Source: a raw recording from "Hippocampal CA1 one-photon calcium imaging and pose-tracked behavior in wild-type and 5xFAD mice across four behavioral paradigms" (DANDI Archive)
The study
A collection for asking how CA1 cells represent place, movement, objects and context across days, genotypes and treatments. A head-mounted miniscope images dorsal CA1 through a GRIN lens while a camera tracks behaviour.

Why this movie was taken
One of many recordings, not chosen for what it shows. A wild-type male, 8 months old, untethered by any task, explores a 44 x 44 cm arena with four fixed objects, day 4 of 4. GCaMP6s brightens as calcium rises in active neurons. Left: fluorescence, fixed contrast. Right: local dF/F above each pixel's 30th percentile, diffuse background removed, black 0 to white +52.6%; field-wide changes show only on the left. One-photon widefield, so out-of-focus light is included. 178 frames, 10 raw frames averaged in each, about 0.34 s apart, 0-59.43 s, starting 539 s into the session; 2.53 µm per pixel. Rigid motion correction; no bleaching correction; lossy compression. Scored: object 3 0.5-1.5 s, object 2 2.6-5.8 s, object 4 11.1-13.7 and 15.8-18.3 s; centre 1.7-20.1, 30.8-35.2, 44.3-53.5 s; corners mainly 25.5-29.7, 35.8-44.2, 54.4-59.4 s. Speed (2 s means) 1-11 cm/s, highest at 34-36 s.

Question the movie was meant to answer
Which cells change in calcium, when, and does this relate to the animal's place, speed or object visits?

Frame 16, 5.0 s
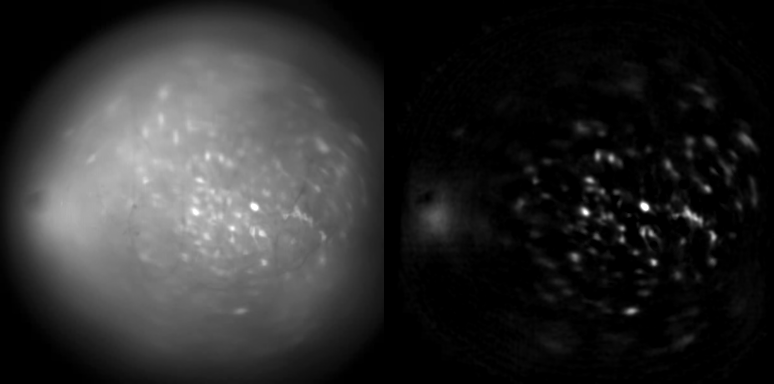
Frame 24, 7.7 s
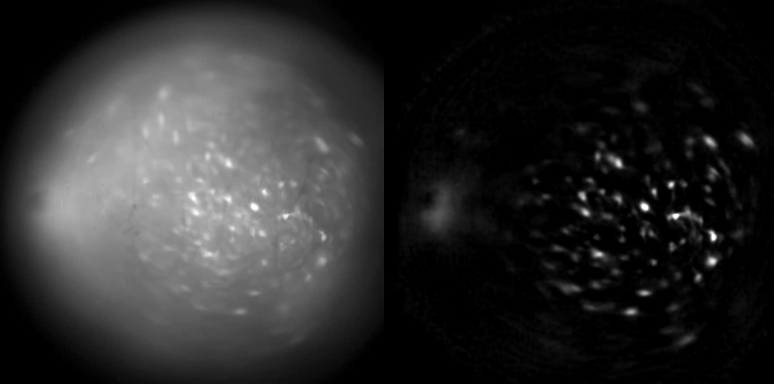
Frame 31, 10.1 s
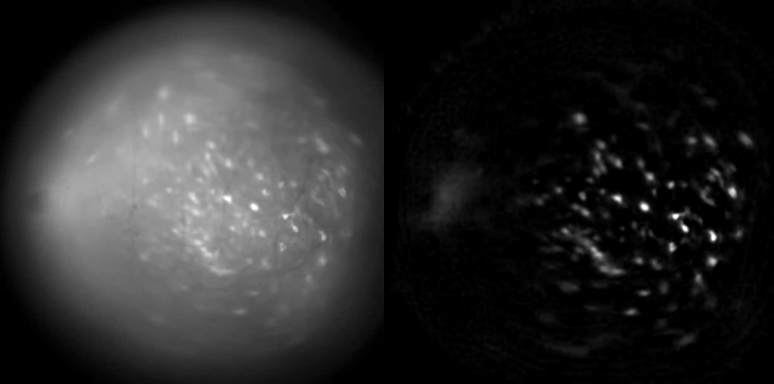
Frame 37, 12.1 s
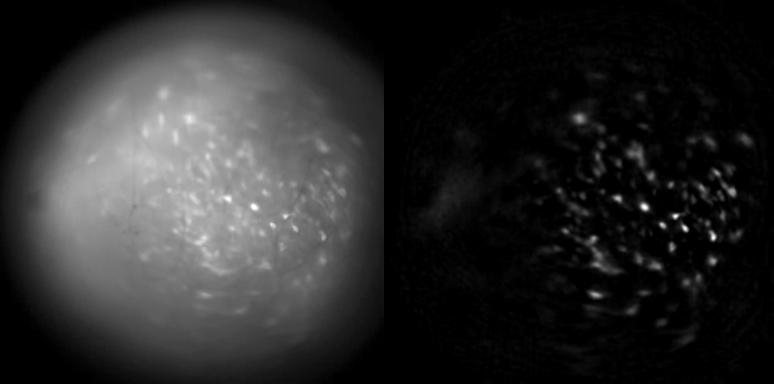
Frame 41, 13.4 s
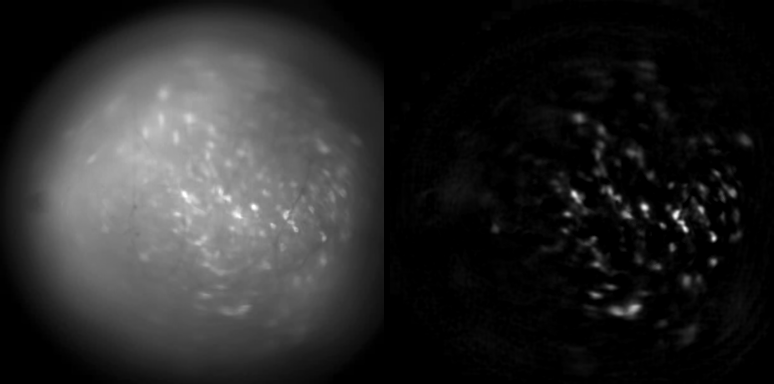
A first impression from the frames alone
Calcium appears in branched processes first and reaches a compact body seconds later, twice, resembling centripetal astrocyte signalling. Seen: the branched structure lights by 3.4 s, its inner end is brightest by 7.4 s, and a compact body just below brightens from 8.1 s as the outer arm fades. Again, a patch appears by 36.9 s, becomes a band by 37.9 s, and condenses by 38.9 s into a bright body with a fork. The fork fades while the body holds to about 43 s. Haze above it also condenses into a compact cell by 41-42 s. Known: back-propagating spikes cross dendrites in milliseconds and run outward from the soma. Slow process-to-soma calcium over seconds, favoured after arousal, has been described in mouse hippocampal astrocytes, and CAG-driven AAV can label some astrocytes. Inference: the second event follows the fastest run by 1-3 s, so a few sensor-expressing astrocytes may be integrating local activity among neurons. Local dendritic calcium or overlapping cells are not excluded.

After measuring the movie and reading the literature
Branch-then-body brightening is probably neighbouring parts, not astrocyte waves
Two spots in a mouse hippocampus movie look as if calcium creeps along a branch into a cell body; in one, measurement shows separate pieces switching on out of that order, and in the other this movie is too slow and too blurred in depth to tell a creeping signal from neighbouring cells.

Both structures are real: one looks like a thin branched shaft about 80 µm long, the other a forked patch joined by a band to a bright body. They appear in raw fluorescence as well as the processed panel, with residual motion of 0.3 px or less. Cell type, and whether touching pieces belong to one cell, cannot be tested in this movie.

In one of the two events the claimed order is wrong. About 70 µm of shaft, including the inner end said to light later, rises together within one or two 0.34 s frames at about 3.4 s. The outer tip follows at about 5 s. The inner end rises again at 5.7 s while the shaft is flat, and the body below switches on at 8.1 s, across a dark trough. Artificial waves of 10-40 µm/s placed on this path came back as clear ramps, so a slow wave would have been seen. Of seven inner-end onsets, six occur with the shaft flat. However, the inner end did rise within 5 s after two of three shaft onsets.

In the other event the order is right: fork 36.6 s, band about 37 s, body 37.9 s. The same fork footprint lit alone at 30.9 s (r = 0.93) with the body dark. That fits separate elements, but also a failed propagation. Here the control came out neutral: an injected 30 µm/s ramp over 40 µm looks as step-like as static domains. This event therefore stays undecided.

More broadly, bodies followed elongated flashes in 50 pairs and preceded them in 35 over six movies (p = 0.13). The main movie alone leans towards branch first: 25 against 18.7 expected by shifting times (p = 0.04), though per flash, 17 of 37 against 13.6, p = 0.10. Rise times at six of seven sites lie within the range of other cells. Elongated flashes do not follow speed, on one fast run only.

The best explanation, inferred, is neighbouring or overlapping neuronal elements, including horizontal dendrites, active seconds apart and projected into one plane (about 0.78). A dendrite engaging its own soma is the main rival (about 0.15). Astrocyte signalling is unlikely (about 0.06): the nearest opened paper, PMC11089000, describes graded delays of several seconds, mostly synchronous across cells. Local dendritic calcium in CA1 interneurons (PMC6428725) and source overlap in one-photon recordings (PMC5871355) are already known, so nothing is left as new.

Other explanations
Dendritic calcium followed by stronger firing of the same neuron's soma: about 0.15. For: thin continuous shaft with a bright inner end that shares its first step; inner end later than shaft on 2 of 3 occasions; B's order. Against: 4 of 7 inner-end onsets have no shaft onset at or within 5 s before; the fork fires without the body at 30.9 s; continuity cannot be shown with one-photon light.

Centripetal astrocyte calcium: about 0.06. For: CAG is not neuron-specific (established knowledge); B's order; published astrocyte events can fail to reach the soma, which would fit the fork alone (PMC11089000). Against: no ramp in A, tip late, neuron-like rise in 6 of 7 sites, no speed link. Published signals lag spiking by about 2.5 s in distal processes and 9 s centrally and are mostly synchronous across cells. The arousal link was not testable: one fast run, no pupil data.

Artefact of motion, splicing or display: about 0.01. Motion 0.3 px or less, no duplicate frames. Processing could contribute to the look, not the onsets: the right panel clips to white, exaggerating condensation; 10-frame averaging turns motion into steps and hides order below 0.34 s. Projection of depth into one plane can by itself make separate elements look joined; that is the preferred explanation.

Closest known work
Nearest opened: PMC11089000, CA1 astrocytes, process-to-soma calcium over seconds, gated by arousal. Same region and GCaMP6s; differs in being two-photon, astrocyte-labelled and population-synchronous with graded delays. Event A here has no graded delays; B cannot be resolved. Nothing is left as new.
PMC6428725 (opened): CA1 oriens/alveus interneurons in awake mice, spreading and local calcium in horizontal dendrites; a known neuronal source for branched flashes. Two-photon, dendrites traced to somata.
PMC5871355 (opened): one-photon microendoscope data have high spatial overlap that needs demixing.
PMC10278990 (opened): cortical astrocytes, distal processes then soma during locomotion; different region and labelled cells.
PMC11623684 (opened): AAV-DJ expresses in CA1, tested with hSyn, so silent on CAG in astrocytes.
PMC8815790 (abstract only): adjacent sources cause false transients.
PMC13475495 (abstract only): CA3 dendrites generally synchronous with the soma.

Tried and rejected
Local NMF with 6-10 components explained 76-92% of variance but was dominated by brighter neighbours and did not isolate the branches; step footprints were used instead.
A looser before/after count gave 78 vs 52 in the main movie, in the first reader's direction, with repeated pairs and its output truncated before the other movies finished. The stricter count gave 25 vs 13 in main and 50 vs 35 pooled.
The 43.3 s rise near the shaft apex was dropped as a repeat: its step footprint is unrelated (r=-0.02). The tighter shaft mask has onsets at 3.4, 29.2 and 40.3 s.
Fork-site rises at 6.0 and 8.4 s were not counted as clean repeats.
An injected-ramp control on B's path did not separate ramp from steps.
Speed alignment rests on one fast run and 2 s bins. Raw 30 Hz frames, the authors' footprints and tissue were not available; the clip is 59 s of a ten-minute session.

